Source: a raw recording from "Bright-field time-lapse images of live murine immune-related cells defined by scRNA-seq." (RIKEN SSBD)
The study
Single live mouse cells were filmed, then isolated by an automated cell picker and profiled by single-cell RNA sequencing, which gave each cell its type. One set covers three cell lines (T cell, leukemia, hematopoietic progenitor); the other covers primary blood CD4+ T, CD8+ T and B cells.

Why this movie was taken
It is one of many recordings pairing a cell's appearance over time with its sequenced type; it was not chosen for any event and may be uneventful. This cell was typed as the leukemia line; the three lines were imaged as a mixture (inferred from the file name). No treatment, stimulus or control is recorded; medium, temperature and substrate are unknown. Greyscale bright field, 20x objective, one focal plane, no reporter: brightness is optical contrast and depends on focus. 30 frames, 1 min apart, 0 to 29 min. The field is a 32 x 32 µm crop, enlarged 4x to 0.08 µm per pixel, with fixed contrast and no frames dropped or averaged. The crop appears re-centred on the cell in each frame (inferred), so travel cannot be measured and surroundings may shift. Any other cell in view is of unknown type.

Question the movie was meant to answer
What do the shape, outline and internal texture of this cell look like over 29 min, and do they change?

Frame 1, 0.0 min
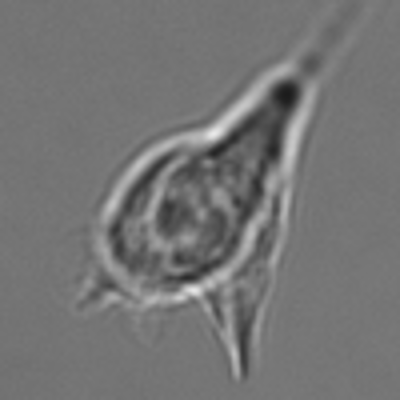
This mouse leukemia-line cell is polarised and probably attached rather than drifting as a sphere, the default shape of many suspended blood cells. Its body, roughly 12 µm wide, tapers into a neck that continues as a thin process running out of the field. A thin, pointed sheet with straight edges stretches from the flank, and short spikes project from the opposite side of the rounded end. Straight, taut edges like these suggest membrane held at distant adhesion points and pulled by actomyosin, although a still frame cannot tell an advancing protrusion from a retraction fibre left behind.

Inside, a curved boundary probably marks the nuclear envelope, enclosing dark patches that may be nucleoli or dense chromatin; this would fit an interphase cell. Granular cytoplasm fills the space around it and the neck, where a compact dark body sits at the tip, perhaps a vesicle or simply thick cytoplasm in the narrowing.

In such cells, actin polymerisation pushes the membrane out, myosin contracts the cortex, and adhesions decide which extensions persist. With no stimulus recorded, the movie follows how this balance shapes the cell unprompted over 29 minutes, to be paired with its transcriptome. Which end leads, if either, is still open.

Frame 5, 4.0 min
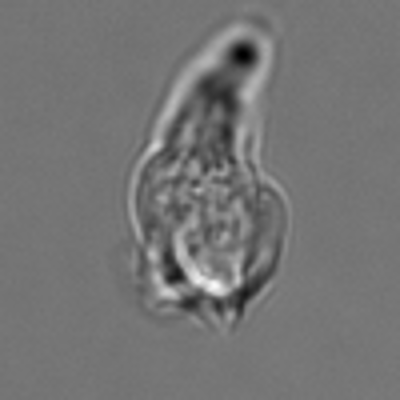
The cell is being drawn, or is crawling, toward the end that bears its neck, even though its most active membrane lies at the rounded end. Measured against the fixed background texture, the neck tip moves about 7 µm in 4 min along the line of the long process, while the body swings sideways to follow, about 9 µm in all. The rounded end is therefore not leading yet.

The straight, pointed sheet narrows by 1 min and then gives way to softer folds. By 3 to 4 min, thin rounded lobes bulge from both flanks and ruffled membrane gathers at the far end. Actin assembly is probably driving this spreading; pressure-driven blebbing could also contribute to the smooth lobes. The fainter rim and clearer granules suggest that the body is flattening, though a focus shift could add to this.

Meanwhile less of the long process shows, until the neck ends almost bluntly, still carrying its dark body. Because the neck moves along the process's own line, the process is probably a tether attached farther out and drawn in, or a thin leading extension, rather than a fibre left behind. Sharp shoulders where neck meets body at 3 min hint at a contractile cortex there.

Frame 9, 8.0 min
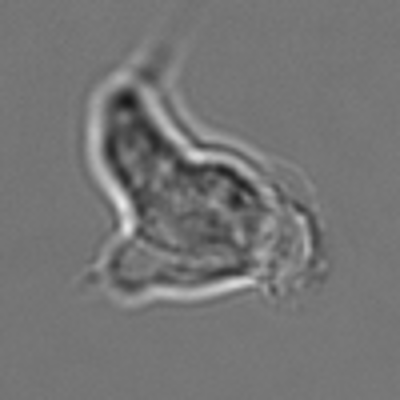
The cell cycles between spreading and contraction, then bends and shifts quickly toward one new, ruffled side. By 5 min the flank lobes are gone and the body is a smooth pear; at 6 min it is rounder still, with one stubby process at the end opposite the neck. Cortical myosin tension probably outweighs actin-driven protrusion here. Rounding also exposes a nucleus about 8 µm wide with a dark patch, probably a nucleolus, which strengthens the interphase reading.

By 7 min, thin flank sheets and pointed folds return. Up to then the cell creeps only 1 to 3 µm per minute, still toward the neck side. In the next minute the body jumps about 10 µm and bends sharply, with one corner ruffling broadly on the side it moved to, while the opposite corner forms a smooth, blunt lobe with fine spikes. Competing protrusions like these let migrating leukocytes explore and turn without a guiding cue, which is probably part of what happens here.

The neck keeps its dark body and again shows its tail, pointing as at the start. The neck tip has kept to that line, so pull from the tail could also have contributed to the jump.

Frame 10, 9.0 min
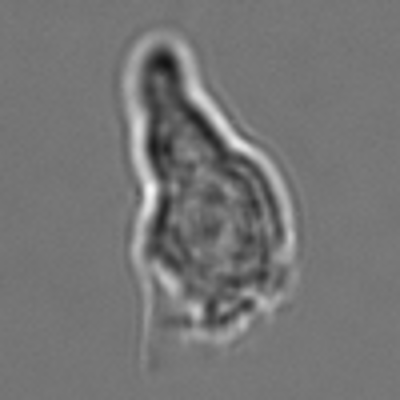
The cell resolves its divided front into one and straightens along a single axis. The ruffled side holds its ground to within about 2 µm, while the ground under the blunt side lobe of 8 min is vacated by about 5 µm. One protrusion has therefore been kept and the other withdrawn, perhaps through shared actin supply and membrane tension.

A thin, straight strand about 8 µm long now runs forward from the shoulder on the lobe's former side. It could be a fibre still adhering near where the lobe retracted, or the taut edge of a very thin sheet.

The neck is narrower and ends in a smooth, rounded tip with its dark body in place and no visible tail. Its tip has moved another 7 µm and now occupies ground where the tail lay a minute before. The process seen since the start has therefore probably been drawn into the neck, although defocus could hide a remnant. In 9 min the tip has travelled about 24 µm almost exactly along the line that process first marked. The nucleus again looks round, with dark patches inside, and sits in the broad body behind the ruffles.

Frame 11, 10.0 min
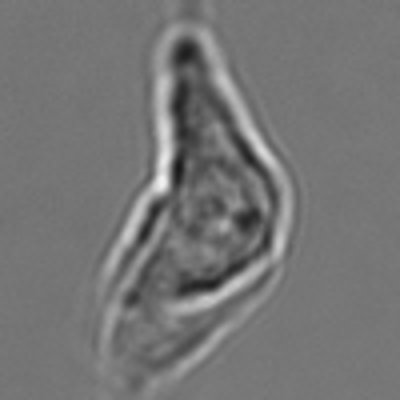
The cell reverses direction: it stops moving toward its neck and begins to advance away from it. Its ruffled front becomes a broad, thin lamella, reaching roughly 6 to 8 µm beyond the body, and the body shifts about 6 µm the same way. The new sheet's outer edge starts at the same shoulder, within about 2 µm of its place at 9 min, which favours reading the strand there as the edge of a very thin sheet. Actin assembly probably drove the spreading, with the folded membrane of the ruffles perhaps supplying surface. Such growth within a minute is plausible for a leukocyte, but part of the sheet may already have been there, too thin to see.

The thick body now ends in a smooth, oblique border, with the nucleus kept behind it. A dark spot beside the nucleus could be a vesicle or a nucleolus brought into focus.

The neck tapers more sharply and has become the true rear, its tip moving only about 4 µm as the front runs ahead. A faint tail leaves the tip, running back over the ground the neck held at 9 min. It is therefore probably a fibre newly drawn out as the rear pulls away, not the earlier process reappearing.

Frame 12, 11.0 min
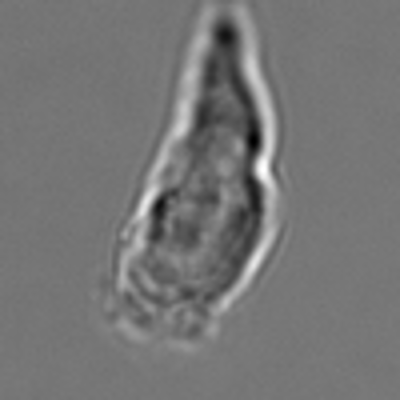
The cell body flows over its lamella and beyond it. The rear tip and the body each move about 10 µm forward in this minute, and granular cytoplasm now covers the ground the broad sheet occupied at 10 min. The front edge itself lies about 8 µm farther on, as short, crumpled ruffles only about 3 to 4 µm deep. The sheet therefore did not simply collapse backward; it was filled and overtaken. Myosin contraction at the rear probably helps push the contents forward while actin at the front folds into ruffles. The nucleus, less sharply outlined, seems to lie about 3 µm farther from the neck tip than before. The cell as a whole is slightly shorter because its rear moves more than its front.

The flank shoulder where the sheet began has smoothed, with a thin strip of cytoplasm or membrane spanning the former angle. A sharp notch now indents the opposite flank, just behind the nucleus. Because it is one-sided, it looks more like local cortical contraction or a fold between neck and body than a complete constriction ring.

The neck keeps its dark body, so the front–rear axis persists; its tip nears the field edge, hiding any tail.

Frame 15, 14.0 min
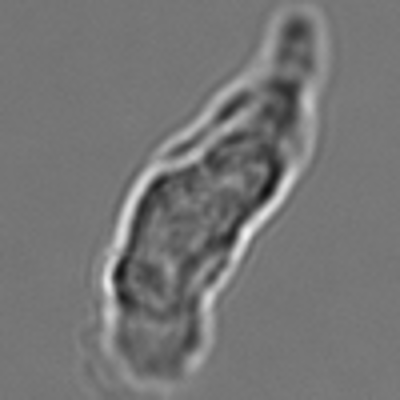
The cell extends a new front and its body follows into it, travelling about 8 µm per minute. After the ruffles fold back against the body at 12 min, the body smooths into a teardrop by 13 min and sends out one narrow, blunt process, about 8 µm long and 3 µm wide, from a front corner. A minute later the body itself occupies the ground where that process stood, and a lobe 7 to 8 µm wide lies about 10 µm beyond the process's former tip. The process therefore pointed the way and was widened and filled rather than retracted, probably by rear contraction along with actin assembly. The lobe is nearly free of granules, as in an actin-rich pseudopod or a fresh bleb.

The rear lags, moving about 5 µm in the last minute, which leaves a bend spanned by a thin web of membrane. The notch of 11 min, which met a similar flank sheet at 12 min and vanished by 13 min, now looks more like a fold than a local contraction. The neck ends in a blunt knob with a fainter dark body, and the nuclear outline is unclear; the whole cell is softly focused here.

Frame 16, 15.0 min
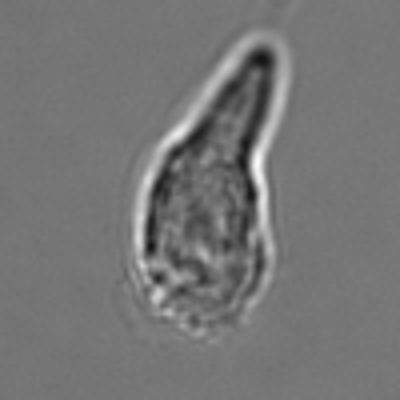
The cell draws its lagging rear forward after the stretch at 14 min, shortening from about 29 to 24 µm and straightening its bend. The rear tip advances about 13 µm in this minute while the front edge gains only about 5 µm, so the shortening is a rear catching up, not a front falling back. Myosin-driven contraction probably powers it, as known for the uropod of migrating neutrophils (PMC3808352). The blunt knob and bent neck become a smooth cone, and the thin web that bridged the bend is gone, either absorbed into the neck or drawn flat against it.

The clear front lobe has also gone, leaving small, crumpled ruffles and a thin rim along one front flank. Granular cytoplasm now covers the ground the lobe held, so the body has flowed into it. This repeats the sequence of 10 to 11 min, strengthening the case for a protrusion–contraction cycle that produces real net advance.

The dark body is again distinct at the neck tip, so its fading at 14 min was probably a focus effect. A faint strand beyond the tip suggests a tail is still being drawn out.

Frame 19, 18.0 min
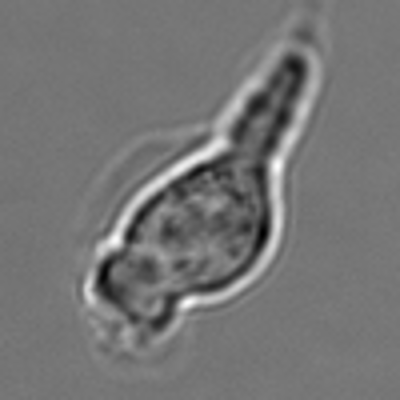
The cell slips back briefly, then surges forward on the same front–rear axis. At 16 min the body and neck recoil about 3 µm toward the rear, and the compact body uncovers a thin, tongue-like sheet at least 9 µm long that reaches the field edge. Part of this sheet lies on ground the thick front held a minute earlier, so it is probably membrane left spread there as well as new protrusion. It is nearly granule-free with transverse folds, which fits an actin-rich, ruffling sheet better than a smooth pressure bleb.

By 17 min the body has advanced about 15 µm and its rear about 13 µm, overrunning the sheet; it now ends in a thick, concave front with one corner drawn into a horn. A minute later the front has moved on over the horn's ground as a blunt lobe about 7 µm wide with small ruffles.

The oval body, probably holding the nucleus, now sits between indentations at the lobe's base and a narrower, tubular neck. Cortical contraction may shape both junctions, but a bulky nucleus between slimmer ends would look similar. A faint flank sheet spans the neck junction, suggesting membrane remains stretched or adherent there. The dark body and tail persist at the rear, with a second dark spot about 4 µm away along the neck.

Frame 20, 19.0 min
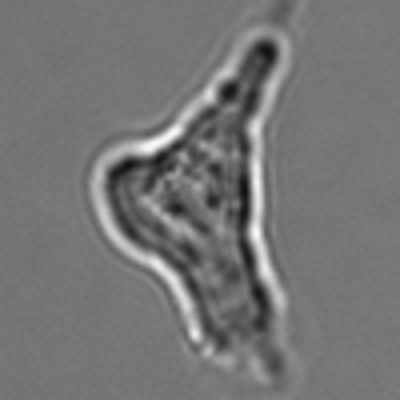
The cell abandons its old front and drives a new one out of the opposite front corner, while keeping its rear. The front–rear axis turns by about 30°, yet total length stays near 27 µm, because the rear moves forward about 11 µm as the front advances. A longer extension, about 5 to 6 µm wide, now leads, tipped with ruffles and a small horn at one corner.

The body bulges on the other flank, and this bulge stands on the ground where the blunt lobe was at 18 min. It is therefore most probably the old lobe, stalled and swollen with cytoplasm, rather than a filling of the faint flank sheet farther back; the lobe did not swing round to become the new front. The curved lines along the bulge may be folded membrane or nuclear envelope. The flank opposite is drawn nearly straight, probably under cortical tension.

The indentations at the lobe's base are gone, arguing against a lasting contractile ring. The neck is shorter, probably partly drawn into the body, with its dark body and tail still present and the second dark spot now clear about 4 µm away.

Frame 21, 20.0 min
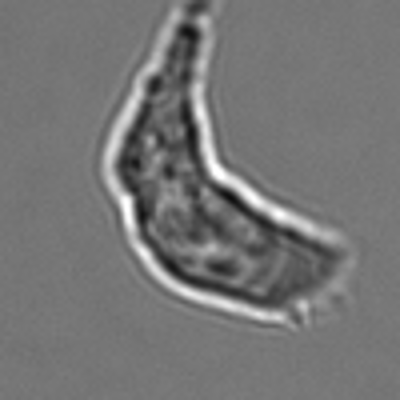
The cell completes the turn begun at 19 min and probably moves its nucleus into the new front. The front swings roughly another 40° the same way, stepping sideways by about 10 µm, while the rear follows about 6 µm behind, so the straight flank becomes a sharp inner bend. Sustained actin assembly on one side probably steers it, with myosin contraction driving the contents round the corner.

The bulge of 19 min is drawn in by about 7 µm and survives only as a slight angle in the flank, as the front thickens to 8 or 9 µm. Its contents have probably been moved into the new front, the usual fate of a losing protrusion. A pale oval with a dark patch, probably the nucleus and nucleolus, now fills the base of this front, while most granules stay behind it at the bend and in the neck. A forward nucleus with organelles behind is typical of fast amoeboid leukocytes (PMC12307229).

Ahead of a curved boundary, a nearly granule-free cap about 4 to 5 µm deep ends in a thin, ruffled, spiky edge, as expected of an actin-rich front. The neck has lengthened again, and its tail remains.

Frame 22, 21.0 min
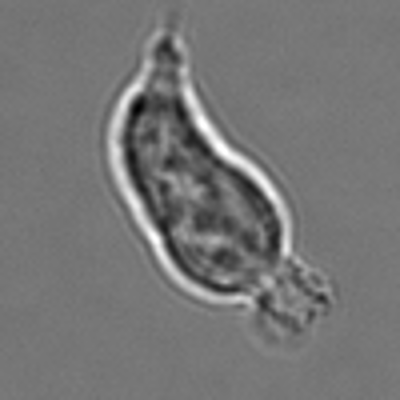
The cell slows, shortens and thickens after its turn, and its clear front cap gives way to a compact bundle of ruffles. Its body moves less than 4 µm in this minute, about half its usual pace, and length along the bent axis falls from about 28 to 25 µm. The sharp inner bend opens into a shallow curve, and the front of the body rounds to about 10 µm wide, as expected if cortical myosin tension pulls the rear, which advances about 4 µm, into line with the new front.

The ground under the cap is now partly covered by the thick body, so the cap was probably part filled and part folded rather than simply lost. Folded membrane about 5 µm long projects from a narrow base, flanked by a very faint, rounded sheet. The sheet could mean that actin-driven spreading continues beneath the ruffles, though it might be out-of-focus membrane. Because the body border is smooth elsewhere, protrusion seems confined to this one site.

The likely nucleolus still lies near the front, so the nucleus has probably kept its forward position, although its outline is lost. The neck shrinks to a short knob as the body broadens behind it; its dark body is fainter and its tail persists.

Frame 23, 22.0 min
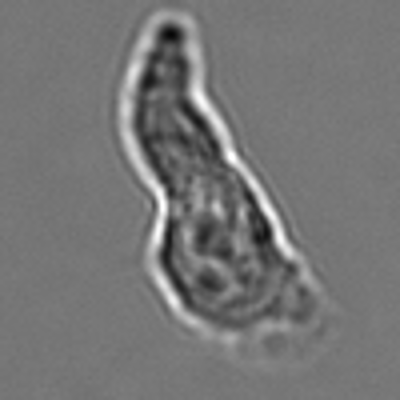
The cell elongates again and broadens its front, beginning another extension phase on the axis set by its turn. The compact ruffles open into a low, thin apron about 9 µm wide and 2 to 3 µm deep along the front. It spreads where the faint sheet lay at 21 min, which favours that sheet having been real, actin-driven protrusion rather than defocused membrane.

Behind it, the body gains a waist about 6 to 7 µm wide, separating a 10 µm front from a granular, tapering rear that has absorbed the short knob. The contents have probably shifted forward, with the cortex tightening behind the nucleus. The flank indentations are offset, however, so bending around a bulky nucleus could explain them without a contractile ring.

Two dark patches now lie in the front, separated by a curved line that may be nuclear envelope or a fold, so which patch is the nucleolus is uncertain. The dark body stays at the rear tip; no tail is visible, though the tip is close to the field edge.

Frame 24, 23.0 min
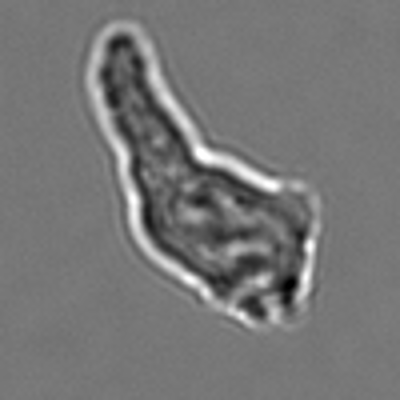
The cell body runs over most of its front apron and widens toward one flank, turning again rather than continuing straight. It moves about 9 µm in this minute, and the thick body now covers most of the ground where the thin apron lay. A compact tuft of folded membrane about 4 µm wide stands at one front corner, while a thin, smooth lobe bulges from the opposite corner. The front between them is nearly straight, perhaps because cortical tension spans two competing protrusions; which of them actin assembly favours is not yet clear.

Granular cytoplasm has probably drained from the rear into the body, which is now about 11 to 12 µm across, leaving a slimmer tubular neck about 10 µm long. One flank indentation of 22 min has smoothed out while the other has sharpened into an inner bend. That supports bending around a bulky nucleus over a contractile ring.

Curved lines just ahead of the bend may mark the nucleus, but its patches cannot be matched to earlier ones. The neck tip is blunter, and its dark body is less compact, through either rearrangement or local defocus. No tail is visible.

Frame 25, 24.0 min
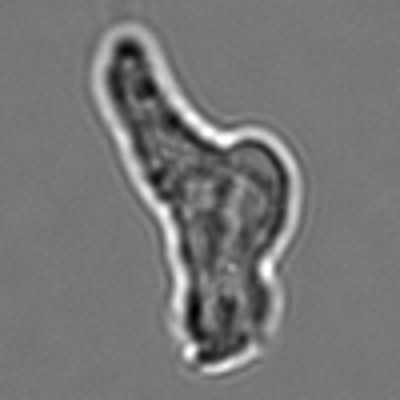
The cell backs the tufted corner, where a new front extends 7 to 8 µm beyond the body. This is real advance over the ground, matched by an 8 µm step of the rear. Actin assembly probably advances this corner, with rear contraction driving contents into it: the front is about 6 µm wide, and dark and pale streaks run lengthwise from the body into it. These could be membrane folds, drawn-out cytoplasm or a stretched nucleus.

The losing lobe's flank now bulges as a smooth dome about 10 µm across, without ruffles, on the ground where that lobe stood. A pale arc lies inside a clear crescent; it may be nuclear envelope, as if the nucleus were pushed aside, or former cortex beneath a pressure-driven bleb. A sharp notch separates the dome from the front, but the opposite flank is only gently curved, so a contractile ring is not needed.

The dark body is compact again at the neck tip, with a second spot about 3 µm behind it. The cell as a whole is no sharper than at 23 min, so the spot's diffuseness then may have been a real rearrangement rather than defocus.

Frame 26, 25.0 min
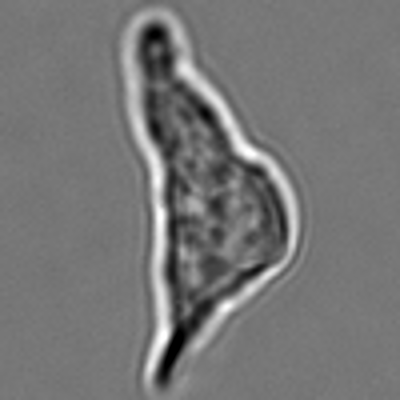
The cell flows into its new front and throws out a stiff-looking spike ahead of it, about 5 µm long and 1 to 2 µm wide. Over the ground the rear advances about 10 µm and the leading point about 13 µm, and granular body now fills the place where the 24 min front stood. The front was therefore overtaken rather than emptied back into the body. The lengthwise streaks are gone, and granular material fills the body and the widening rear. Total length stays near 27 to 29 µm because both ends move. The spike could be a narrow actin-rich protrusion or one corner of the front drawn into a dense ridge.

A straight edge about 8 µm long runs from the body's bulge to the spike. It recalls the taut sheet of 0 min and fits membrane under tension. The bulge lies on the ground of the former front's other corner, so the spike and this corner may again be rivals.

The dome has been left behind as the body moves on, and the new bulge has only a narrow clear crescent, with granular contents close to the membrane. This would fit cytoplasm or the nucleus pressing against the cortex. At the rear, the neck shortens to a small knob that keeps its dark tip.

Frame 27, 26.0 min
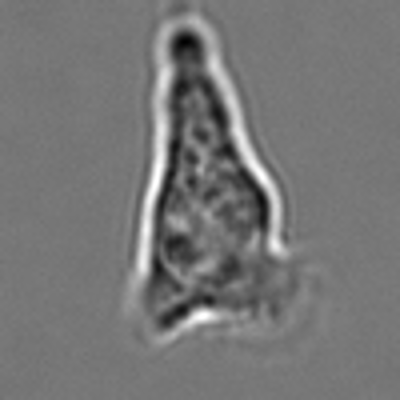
The cell overtakes its spike and opens a thin front at the opposite corner, on the flank that bulged at 25 min, so the advantage passes to that side. The rear advances about 10 µm while the leading edge gains only 3 to 5 µm, so length falls from about 29 to 24 µm and the bent body straightens into a cone. A very thin, granule-free sheet with a ragged edge now reaches some 3 to 4 µm beyond that flank. This looks more like actin-driven spreading than a smooth pressure bleb. The two corners seem to alternate rather than one being settled.

The spike has been shortened to a dense ridge about 4 µm long, chiefly because the body has moved up to it. The front edge is concave beside it, probably folded membrane under tension between the two corners.

A curved line around a dark patch near the ridge may be nuclear envelope and nucleolus. If so, the nucleus remains forward, while distinct granules occupy the tapering rear. The dark body persists at its tip, and a faint strand beyond suggests a tail is still attached.

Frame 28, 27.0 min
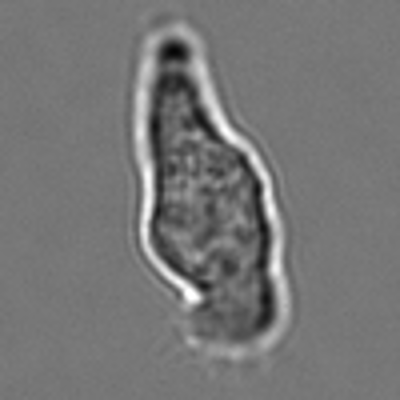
The cell commits its front to the corner that reopened at 26 min, and withdraws the opposite one. The ragged sheet has given way to a blunt, thicker lobe about 7 µm wide and 4 to 5 µm deep, still nearly free of granules. Actin assembly probably opened this corner, and cytoplasm pushed forward by cortical contraction then filled it; the smoother edge also allows some pressure-driven swelling. Very faint spikes beyond it may be fine protrusions.

The dense ridge is gone, and its flank now slopes obliquely to the lobe's base, as if that corner had let go and been pulled in. Length stays near 24 to 25 µm, so the cell mainly redistributes its contents while its axis tilts toward the new front.

The body's shoulder now lies about 3 µm nearer the neck tip, consistent with the rear being drawn in. A dark patch under a curved line at the lobe's base may be nucleolus, but no complete nuclear outline shows. The dark body persists; the tail is not clearly visible, though the rear looks softly focused.

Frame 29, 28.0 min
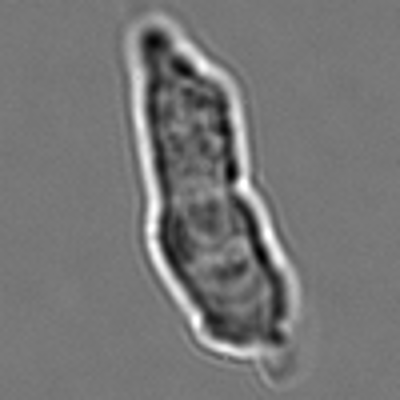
The cell stretches into its chosen front, turning from a tapered cone into a near-tube with a waist. It lengthens from about 26 to 29–31 µm as the lobe, clear at 27 min, thickens and merges with the body. Cortical contraction probably squeezed the contents forward. Beyond the thick front, a new, very thin rounded lobe about 3 µm across emerges at one corner; its smooth outline fits a small bleb or a fresh actin-driven sheet.

A sharp indentation on one flank lies almost level with a shallower one opposite, separating coarse granules behind from stacked pale arcs and dark patches ahead. The arcs may be nuclear envelope or membrane folds; if nuclear, the nucleus now lies ahead of the waist. The near-paired indentations make local cortical constriction more plausible than at 23–24 min, but bending around the nucleus could still explain them.

The rear shoulder moves another 5 µm or so toward the neck tip, leaving only a short knob with its dark body and a second dark spot beside it.

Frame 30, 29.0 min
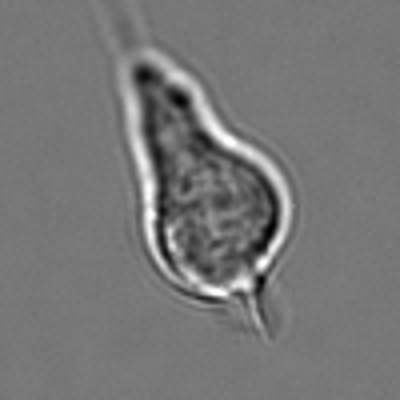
The cell ends the movie by shortening strongly, from about 28 to 20 µm without its thin extensions, and rounding into a pear about 10 to 11 µm wide. Cortical myosin tension probably drives this. Earlier shortenings mostly came from the rear catching up with the front, and the same may have happened here; position over the ground cannot be followed securely across this step, so a collapsing front is not excluded. The thin lobe of 28 min is replaced at the same corner by a stiff-looking spike about 4 µm long in a faint veil. It resembles the 25 min spike and is probably a retraction fibre or folded membrane still adhering there.

The waist is gone, leaving only a concave flank where a slim neck has reappeared, so the near-paired indentations of 28 min were transient, not a lasting constriction. Mottled granules fill the body, and the arcs and nuclear outline are lost even though this is the sharpest view of the cell.

The two dark bodies keep their roughly 3 µm spacing at the rear, which favours discrete structures over thickened cytoplasm. A wide, defocused tail again runs out of the field. Across 29 minutes, the cell repeatedly remakes its front while its neck persists, with no visible division or death.

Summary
This leukemia-line cell behaves like a spontaneously polarised, amoeboid leukocyte: it repeatedly remakes one end while keeping the same tapered neck at the other. Measured against the fixed background texture, it also travels. From 0 to 9 min it moves about 29 µm toward its neck side, the neck tip following the line of its long process. It then reverses and moves about 126 µm the other way by 27 min, near 8 µm per minute, with the neck as rear. Actin assembly probably spreads thin, granule-poor membrane at the front; myosin tension probably draws the rear after it.

After early spreading and rounding (0–6 min), its front divides at 8 min and resolves by 9 min. A broad lamella at 10 min is overrun by the body at 11 min, and similar extension and catch-up follow at 13–15 min; a brief recoil at 16 min precedes a surge at 17 min. A new front replaces the old one in a sharp turn at 19–20 min. From 23 to 27 min two front corners compete before one wins. The cell stretches into a waisted tube at 28 min and shortens into a pear, about 20 µm long, at 29 min; travel in these last two minutes is uncertain. It neither divides nor visibly dies.

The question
The cell's shape and outline change almost every minute, alternating among pear, cone, bent tube and waisted forms. Its edge varies from smooth to ruffled, spiky or lobed; frames at 0, 11, 20, 24 and 29 min show this range. Its asymmetry persists: a tapered neck with a dark body opposite a changing end.

The texture is granular around pale arcs and dark patches, probably nucleus and nucleoli. These are clearest at 0 and 6 min, suggested at 20 min, and lost in mottling at 29 min, when the cell is in good focus. The movie answers clearly for shape and outline, but only partly for texture. A second cell of the same line also kept a blunt knob with a thin tail and remade its front, while one T-line cell stayed nearly round; so few cells cannot define the lines.

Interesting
1. *A lasting neck structure.* A dark body marks the neck tip, though faintly at 12–14 and 21 min, and a second spot lies 3 to 5 µm away at 18–20, 24 and 28–29 min. They could be vesicles, lipid droplets or lysosomes, which gather in the uropod of migrating dendritic cells (PMC8184920); the tip spot could also be thick, rounded cytoplasm acting as a lens. Identity is a guess. Lysosome, lipid and uropod (CD44 or phospho-ERM) labels would test it.

2. *Stretch and catch-up without a recorded stimulus.* Extended fronts seem to vanish around 11, 15, 17, 25 and 26 min, but the front edge advances while body and rear move up by about 8 to 15 µm; only at 16 min does the body slip back. This could be a mechanical actin–myosin cycle or irregular competition between protrusions. Recurrence is clear, but a regular period is not established. Faster, longer imaging with actin and myosin reporters, plus ROCK or Arp2/3 inhibition, would separate them.

3. *A tail that first leads, then trails.* For 9 min the neck tip follows the process's line for about 24 µm, and the process is out of sight by the end. A new tail then appears over ground the neck has just left. The first is probably a tether drawn in, though a thin leading process or pull by fluid is possible; the second is probably a retraction fibre. Membrane-labelled z-stacks in a wider, fixed field would decide, and would reveal any partner cell.

